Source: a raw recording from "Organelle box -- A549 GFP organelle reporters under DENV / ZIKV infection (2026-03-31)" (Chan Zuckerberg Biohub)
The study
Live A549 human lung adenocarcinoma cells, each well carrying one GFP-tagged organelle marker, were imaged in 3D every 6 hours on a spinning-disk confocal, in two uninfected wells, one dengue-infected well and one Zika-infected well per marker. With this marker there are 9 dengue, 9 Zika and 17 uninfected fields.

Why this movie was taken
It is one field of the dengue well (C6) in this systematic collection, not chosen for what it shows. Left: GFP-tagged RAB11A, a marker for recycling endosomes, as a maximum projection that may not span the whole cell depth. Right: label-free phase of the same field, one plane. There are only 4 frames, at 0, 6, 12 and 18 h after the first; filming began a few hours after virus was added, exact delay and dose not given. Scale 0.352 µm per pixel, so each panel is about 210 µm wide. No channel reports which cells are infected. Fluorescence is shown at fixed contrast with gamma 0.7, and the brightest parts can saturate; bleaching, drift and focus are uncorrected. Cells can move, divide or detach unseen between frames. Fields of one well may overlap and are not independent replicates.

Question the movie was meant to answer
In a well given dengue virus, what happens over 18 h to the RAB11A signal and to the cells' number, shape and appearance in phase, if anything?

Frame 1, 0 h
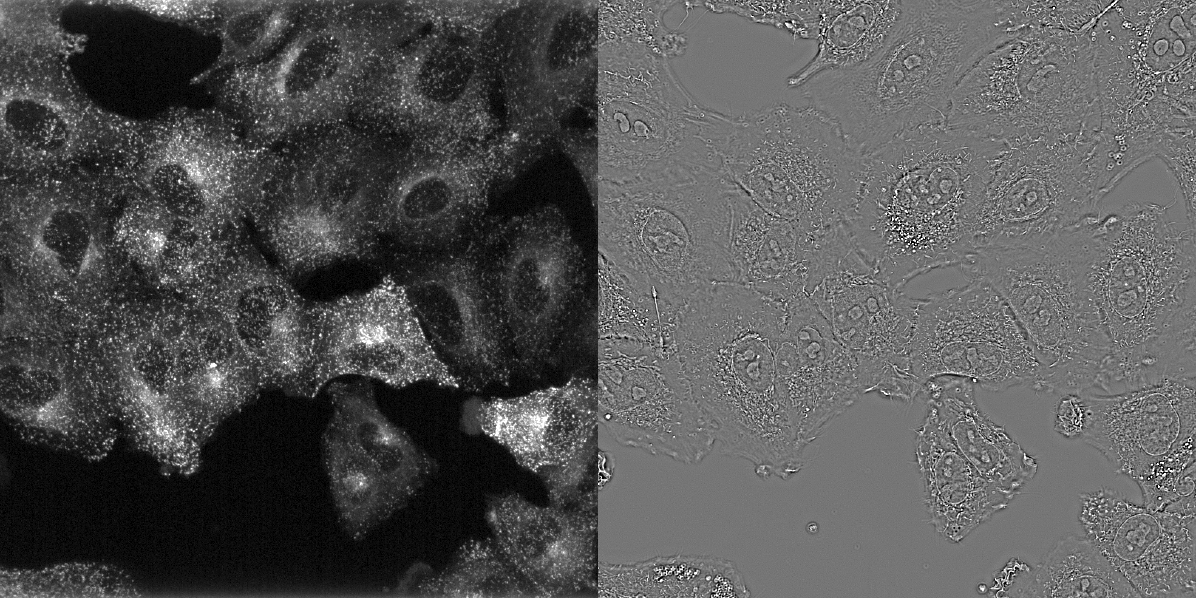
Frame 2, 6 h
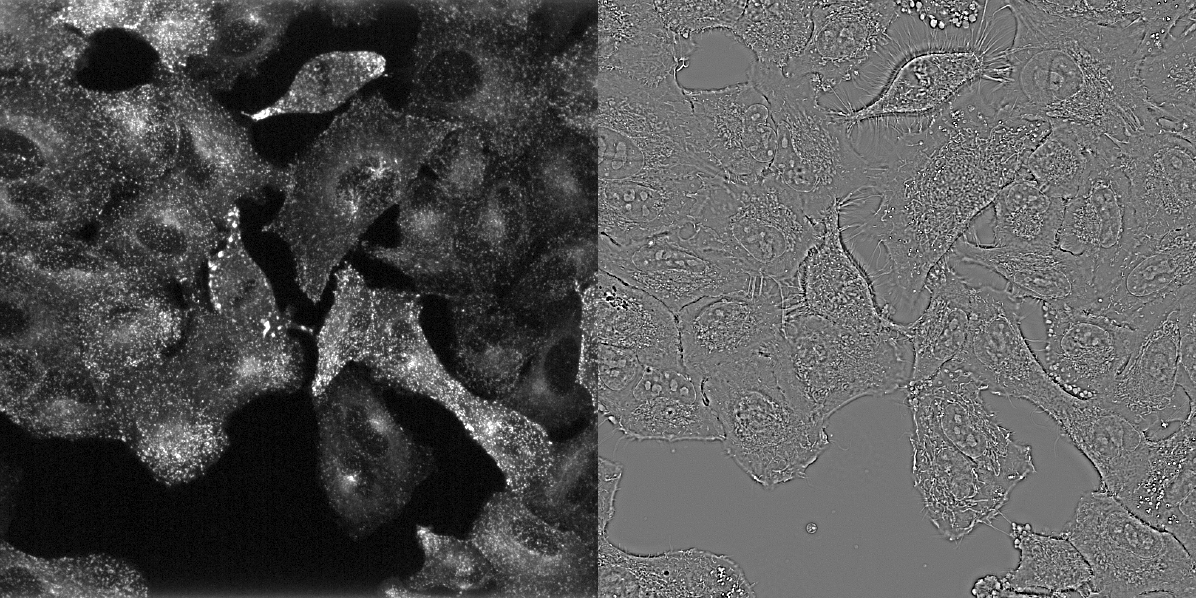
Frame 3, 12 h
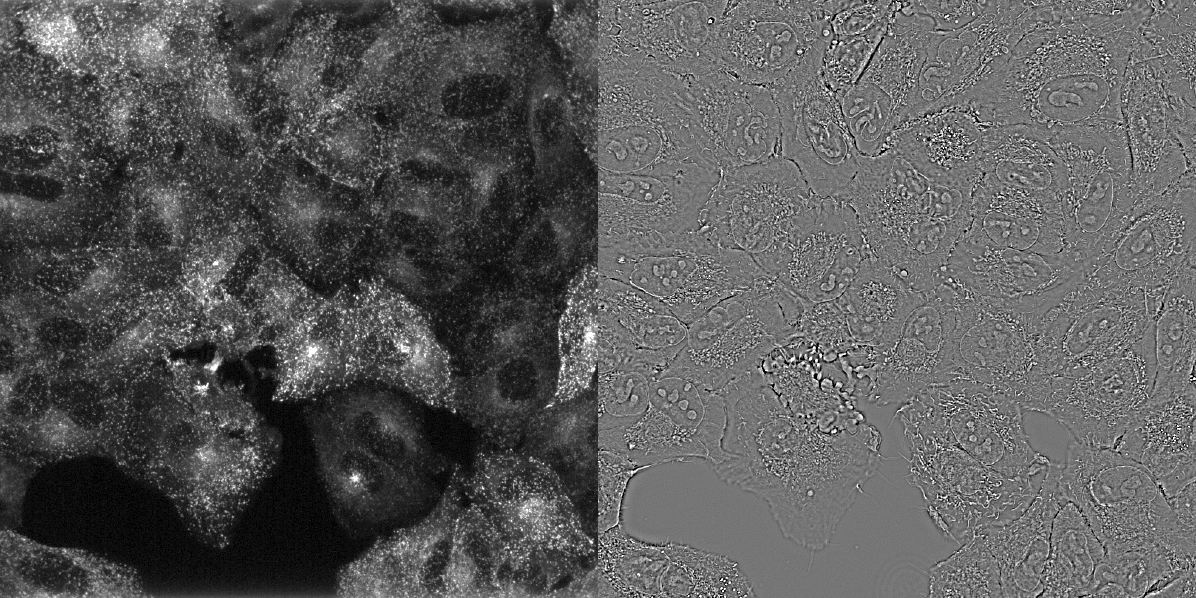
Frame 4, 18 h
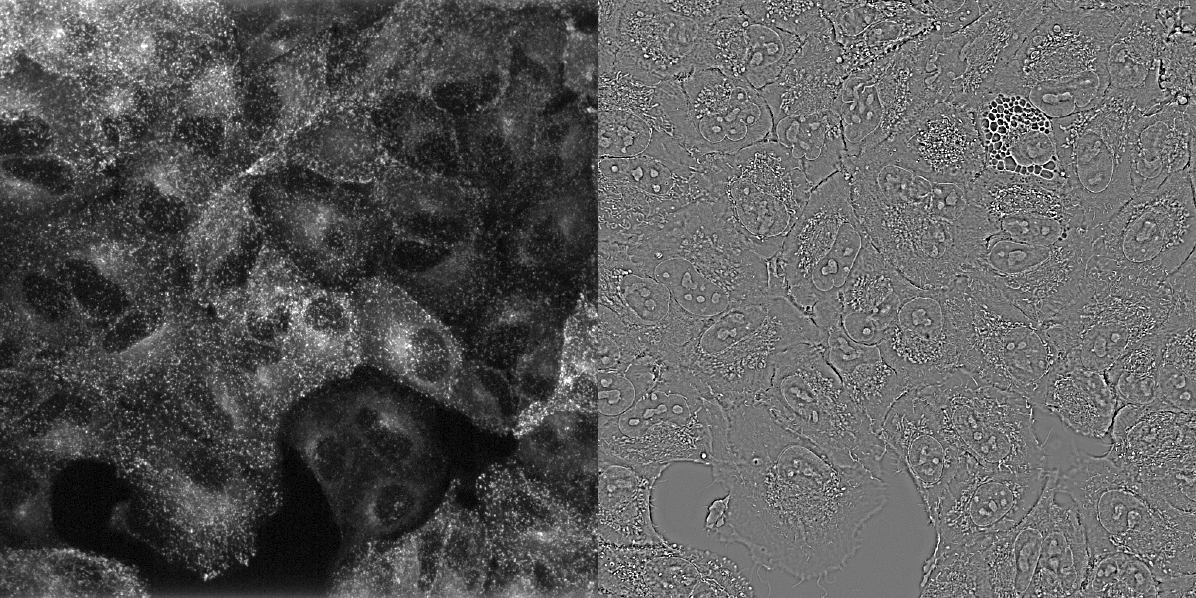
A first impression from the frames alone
A mitosis-like cell with two RAB11A poles is followed by one cell with three nuclei sharing one RAB11A cluster. Seen: a cell with a lobed or double nucleus and a single RAB11A cluster at 0 h; two star-like foci about 15 µm apart with no nuclear outline at 6 h; three nuclei around one cluster at 12 and 18 h. Known: RAB11A endosomes gather at spindle poles and are needed late in cytokinesis. Inference: an already abnormal cell entered mitosis, failed to cleave and then gathered its recycling compartment into one centre serving several nuclei. Tagged RAB11A, viral stress or ordinary tumour-cell error could contribute.

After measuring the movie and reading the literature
Two-poled cell, later one with three nuclei
In one cell of one dengue-well field, recycling endosomes sat at two poles as in a dividing cell, and six hours later the same place held a smaller cell with at least three nuclei around one endosome cluster; an abnormal division is likely, but failed cleavage and any role of the virus are untested.

Three things the claim needs could not be tested: that the 6 h cell is mitotic (no DNA or tubulin), that it is the same cell across 6 h gaps, and that it did not cleave (no membrane label). One measurement speaks against complete cleavage failure.

What is seen, in 1 cell and in 0 of 5 other movies, is this. At 0 h a granular cell has a lobed or double nucleus and one RAB11A cluster. At 6 h it has no nuclear outline in phase and two branched, unsaturated RAB11A foci 15.7 µm apart. At 12 and 18 h the same place holds at least three nuclei beside one cluster, without a visible boundary between them.

The most economical reading is an abnormal mitosis of an already abnormal tumour cell (about 70%). RAB11-family endosomes at mitotic centrosomes are published, although another paper calls them dispersed in metaphase. Multinucleate cells dividing into multinucleate products have been filmed in lung cancer cells under asbestos treatment. The separate elements are not special to dengue: paired foci appear in 2 of 5 other movies, one uninfected and one Zika, and an uninfected cell keeps two nuclei beside one cluster. Rates were not measured, so a dengue effect is neither shown nor excluded; the same holds for the GFP tag.

"Failed to cleave" is weaker than first written. By hand outlines the multinucleate cell at 12 h has 67% of the area and 63% of the GFP of the 6 h cell. Crowding or overlap could explain this, and so could a lost part of the cell. Across its upper edge lies a bounded granular body with no visible nucleus at 12 and 18 h. The two areas sum to 1854 against 1859 µm² at 12 h, and the edge lies 76 degrees from the pole axis. But the sum is 110% at 18 h, the body is about 46% brighter per area than the 6 h cell, its RAB11A peak is weak, and it was chosen after seeing it. A similar body appears in an uninfected field. I give a nucleus-free sister 12%.

The maximum projection can merge overlapping cells and fill nuclear holes, and single-plane phase can hide a nucleus or a boundary; both could make several cells look like one, or a nucleated cell look empty. Replacement or overlap (20%) and fusion (10%) remain. The record has no paper. In kind this is known; new is only one RAB11A-labelled example. The archive's phase z-stack and predicted nucleus and membrane channels are the cheap next check.

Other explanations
(a) Replacement or overlap by another multinucleate cell, about 20%: for, 6 h gaps, movement, smaller area; against, same place and dim mean GFP, no other such cell recognised nearby at 6 h (by eye). (b) Cell fusion, including re-fusion of daughters, about 10%: not excluded; cytokinesis regression and fusion filmed in fibre-treated RPE-1 and LC-HK2 cells. (c) Unequal cleavage with a nucleus-free sister, about 12%, part of the 25% above; see novel case. (d) Dengue as cause: untested, no infection channel, no rates. (e) GFP-RAB11A as cause: untested, no untagged movie; RAB11 loss raises bi- or multinucleation in HeLa, but that is loss, not tagging. (f) Imaging artefact: the two foci are unsaturated and branched, and the nuclei recur in two frames, so unlikely for these. The maximum projection can merge overlying cells, fill nuclear holes and fake a shared cluster, and single-plane phase can miss a nucleus or boundary; so 'one cell' and 'no nucleus' could be products of the projection.

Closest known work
Nearest opened: PMC4891019 (passages), time-lapse of chrysotile-treated RPE-1 and LC-HK2 lung cancer cells: multinucleate cells go through abnormal mitosis and products fuse into bi- or multinucleate cells. Same: abnormal cell, mitosis, multinucleate product. Differs: fibre treatment, other lines, no RAB11A, dense sampling. Left as new: only that one GFP-RAB11A A549 cell shows two RAB11A poles and later one cluster by several nuclei. PMC8933627 (opened, passages): Rab11 endosomes at centrosomes in mitotic exit, RAB11A loss gives binucleate HeLa cells. PMC12395799 (opened, passages): RAB11 depletion raises abnormal nuclei; states Rab11 endosomes are normally dispersed in metaphase, unlike here. PMC11321699 (opened, passages): mitotic endosomes congregate at centrosomes with OCLN and FIP5, presumably through RAB11. PMC2289843 (opened, passages): 1 of 12 multipolar tumour mitoses reverted to interphase undivided. PMC4443816 (opened, passages): cytokinesis failure in trisomic DLD1 cells, no RAB11A. PMC9957731 (abstract only): polyploid giant cancer cells by endomitosis or karyokinesis without cytokinesis.

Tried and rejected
Phase cross-correlation for phase-panel drift failed. A second daughter to the right: neighbours appear to map one to one from 6 to 12 h by eye. The bright spindle-shaped 6 h cell as source of the nucleus-free body: seems rather to become two bright cells above, by eye, but the body's brightness keeps this open. Tripolar reading: two clear foci only; a weak patch at (398,193), 0.27, is not convincing. Darkest-disc test for a nucleus dropped because it landed near cell edges. Multinucleate cells not counted per condition: boundaries too unclear. Searches for anucleate daughters found nothing close.

